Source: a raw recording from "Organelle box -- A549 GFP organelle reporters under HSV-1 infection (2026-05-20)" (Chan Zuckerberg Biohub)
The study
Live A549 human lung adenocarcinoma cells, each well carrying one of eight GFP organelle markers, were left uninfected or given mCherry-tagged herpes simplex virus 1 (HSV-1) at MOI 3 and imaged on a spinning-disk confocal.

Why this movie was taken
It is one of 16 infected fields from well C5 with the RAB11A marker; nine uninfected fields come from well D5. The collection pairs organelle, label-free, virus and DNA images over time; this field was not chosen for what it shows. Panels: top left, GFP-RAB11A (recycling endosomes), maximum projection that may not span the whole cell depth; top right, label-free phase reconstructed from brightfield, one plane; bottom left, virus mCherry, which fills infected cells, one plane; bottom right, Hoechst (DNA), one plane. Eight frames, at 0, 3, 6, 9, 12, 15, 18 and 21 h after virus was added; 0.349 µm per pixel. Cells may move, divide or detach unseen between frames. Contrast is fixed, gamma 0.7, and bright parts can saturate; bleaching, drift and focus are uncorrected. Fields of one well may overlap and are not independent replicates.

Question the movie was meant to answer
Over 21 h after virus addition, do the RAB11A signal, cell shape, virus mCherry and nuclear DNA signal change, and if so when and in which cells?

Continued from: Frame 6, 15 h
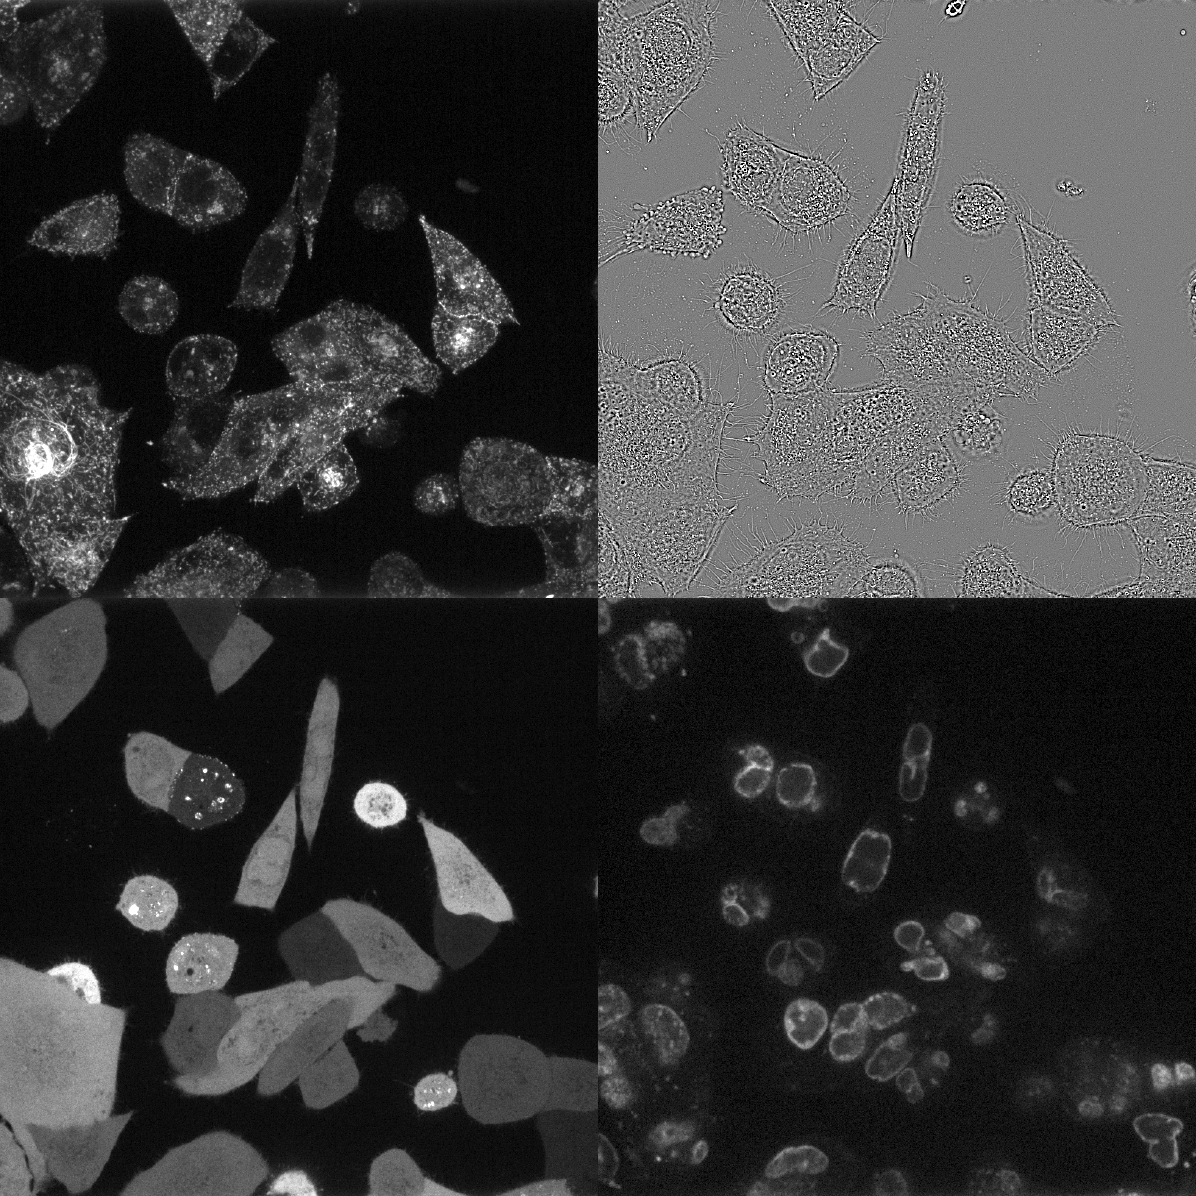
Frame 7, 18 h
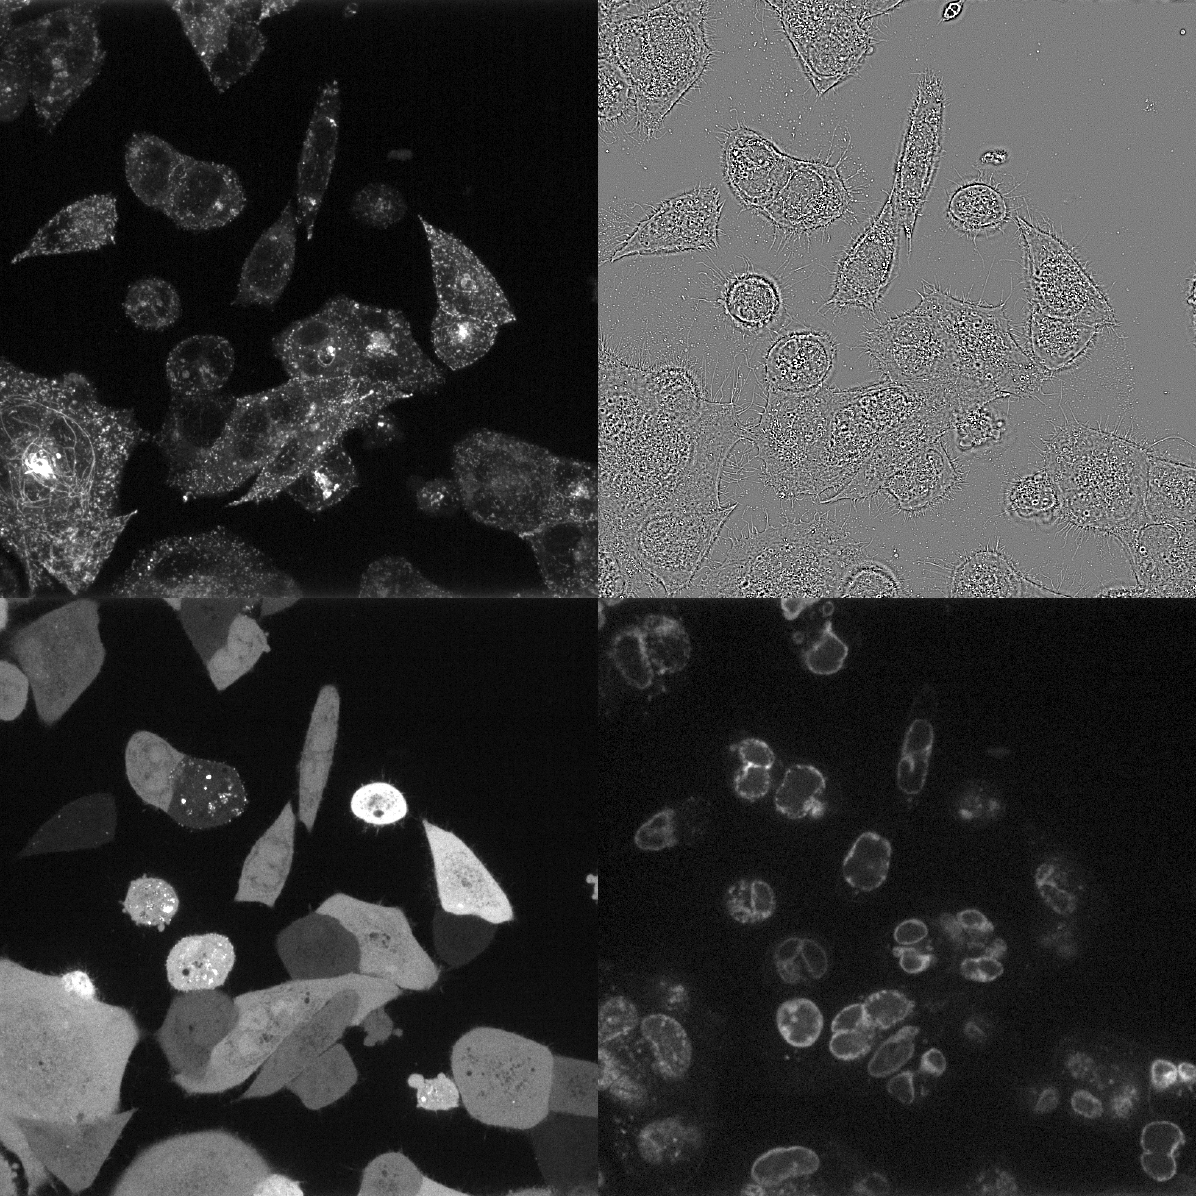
More cells are now gathering recycling membrane beside their nuclei: RAB11A newly forms compact clusters or rings in both members of the central pair, and a small ring in the brighter right-hand cell. The clusters already present in its dim partner and in the small cell below the central group persist, while the large left cell keeps its focus as the surrounding strands spread into wider arcs. In the brighter central and right-hand cells, small mCherry-excluding vesicles sit at the same sites, so membrane compartments are probably packing there, perhaps around the centrosome. Their dimmer partners also have clusters, so clustering does not simply track reporter level.

The left-edge cell has lost its blebs, smoothed and become faintly mCherry-positive throughout, with an oval, rimmed nucleus. Its contraction was partly reversible, and it was probably a late starter.

Reporter keeps rising in the large lower-right cell, roughly doubling, and in one top cell. Blebs mark that top cell and two small rounded cells, a sign of cortical contraction. Blebbing was already present on a few cells at 0 h and was more widespread at 6 h, so it is not specific to this late stage, and death is not shown.

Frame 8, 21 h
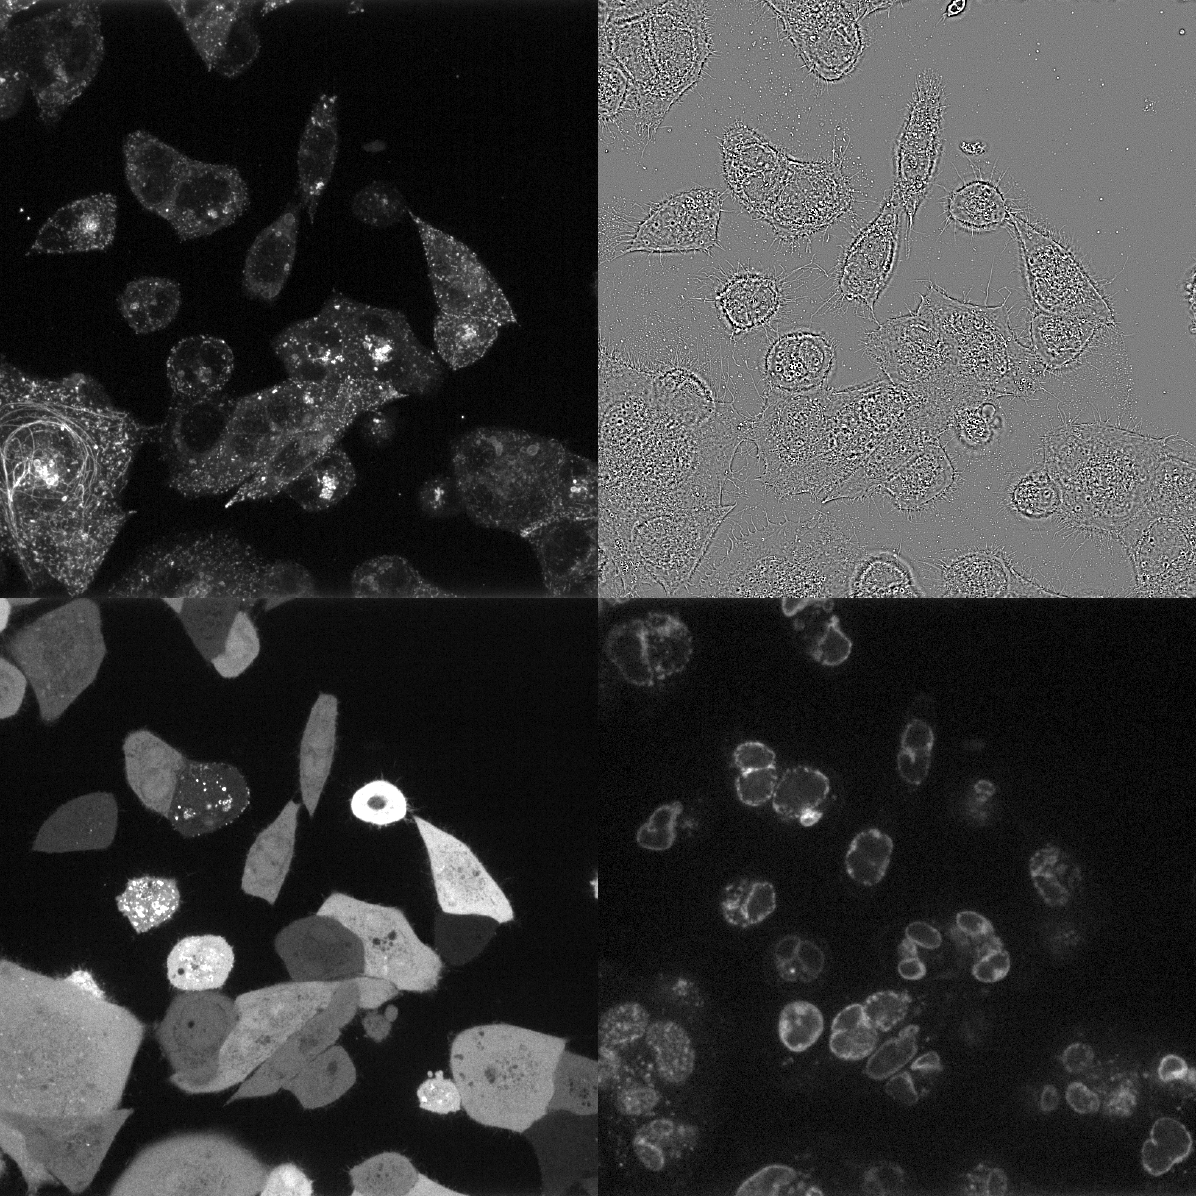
Late infection is now mainly reorganising membranes, with reporter levels near a plateau in many cells. The left-edge late starter, however, more than doubles its mCherry, gathers RAB11A into a new juxtanuclear cluster and develops a clearer hollow nucleus. This sequence within one cell ties clustering to infection more closely. Across the field, the cell area holding concentrated RAB11A is now 2.3%, against 0.5% at 0 h and about 0.5% in two uninfected fields at 21 h.

In the large left cell, RAB11A strands have bundled into thick arcs around a looser, fragmented focus, possibly along coiled microtubules. HSV-1 can instead dismantle microtubules in Vero cells (PMC2882321), and recycling membrane also forms long tubules when fission fails (PMC8262985), so the track is unproven. The central pair's clusters have become coarser, while mCherry-excluding vacuoles enlarge in its brighter member and the large lower-right cell. Swollen endosomes could explain these, but the RAB11A rings in the lower-right cell lie beside them rather than around them.

The small left rounded cell fills with bright mCherry bodies, suggesting reporter aggregation or lysosomal accumulation. In the brightest round cell a single mCherry-free cavity about 5 µm across occupies the middle, where several smaller inclusions lay at 18 h, so vacuoles have probably merged; its DNA, off to one side, is still a small rimmed nucleus. The top cell has lost its blebs, so that contraction was reversible; widespread detachment is not evident by 21 h.

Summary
RAB11A normally recycles internalised membrane to the cell surface, while HSV-1 replicates in the nucleus and probably draws on endosomal membranes for assembly. At 0 h, most cells formed a spread sheet with scattered RAB11A puncta and some juxtanuclear clusters. By 3 to 6 h, many had pulled apart, rounded or elongated, some before mCherry was clear, and cell cover fell from about 67% to 45%, then to 38% by 9 h. mCherry was at the edge of detection in a few cells at 3 h, faint in about eight at 6 h and present in most by 9 to 12 h; the last starter became clearly positive at 18 h. From 6 h, Hoechst moved into rims and partitions around dark nuclear compartments. In the spindle-shaped cell these merged into one cavity by 12 h, as expected if viral replication compartments coalesce and displace chromatin. RAB11A gathered beside nuclei in several cells from 12 h, more widely by 18 h, while puncta persisted. In the large left cell it formed a focus with curved strands at 15 h, then thick arcs at 21 h. Some cells respread, and widespread detachment was not evident by 21 h.

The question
Yes, all four readouts change, in order: shape at 3 to 6 h, mCherry clearly from 6 h, nuclear hollowing from 6 h and widespread by 12 h, then RAB11A clustering mainly at 12 to 21 h. The 0, 6, 12 and 21 h frames show this best. Two uninfected fields show none of this sequence: their cells spread until cover reached 84 to 97%, mCherry stayed at background, mitoses continued, nuclei stayed filled, and concentrated RAB11A stayed below 1% of cell area, against a rise from 0.5% to 2.3% here and a similar rise in a second infected field. The changes therefore go with infection, although each condition is one well. RAB11A clustering is uneven and does not simply track mCherry level. The left-edge cell, which gained diffuse mCherry and a rimmed nucleus at 18 h and then a cluster at 21 h, links them within one cell. Overall Hoechst brightness fell by a third or more in uninfected fields too, so dimming alone cannot be read as loss.

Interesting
First, RAB11A in the large left cell changes from a focus to long arcs around several nuclei (15 to 21 h). Membrane tubules may follow coiled microtubules, perhaps in a fused cell, or lengthen because fission fails. The arcs are clear; the cause and fusion are uncertain. Tubulin and centrosome imaging, nocodazole and a membrane marker would test this.

Second, the upper-left pair's dimmer cell holds bright mCherry bodies from 9 h, some ring-shaped at 15 h, in dim cytoplasm, with puncta along its contact and its free margin. The left-edge cell likewise shows about 20 puncta at 15 h, before its cytoplasm fills. Both may take up released material, not necessarily from a touching neighbour; aggregation of their own reporter remains possible. Lysosome dyes, capsid staining and co-culture with differently labelled donor cells would test this.

Third, cells contract by 6 h, sometimes before clear mCherry, then partly respread: the blebbing upper-left pair is flatter by 12 h. Entry or early viral genes could loosen adhesion; handling stress alone is less likely because uninfected cells kept spreading. UV-inactivated virus, filmed every few minutes with focal-adhesion and actin markers, would separate entry from viral gene expression.

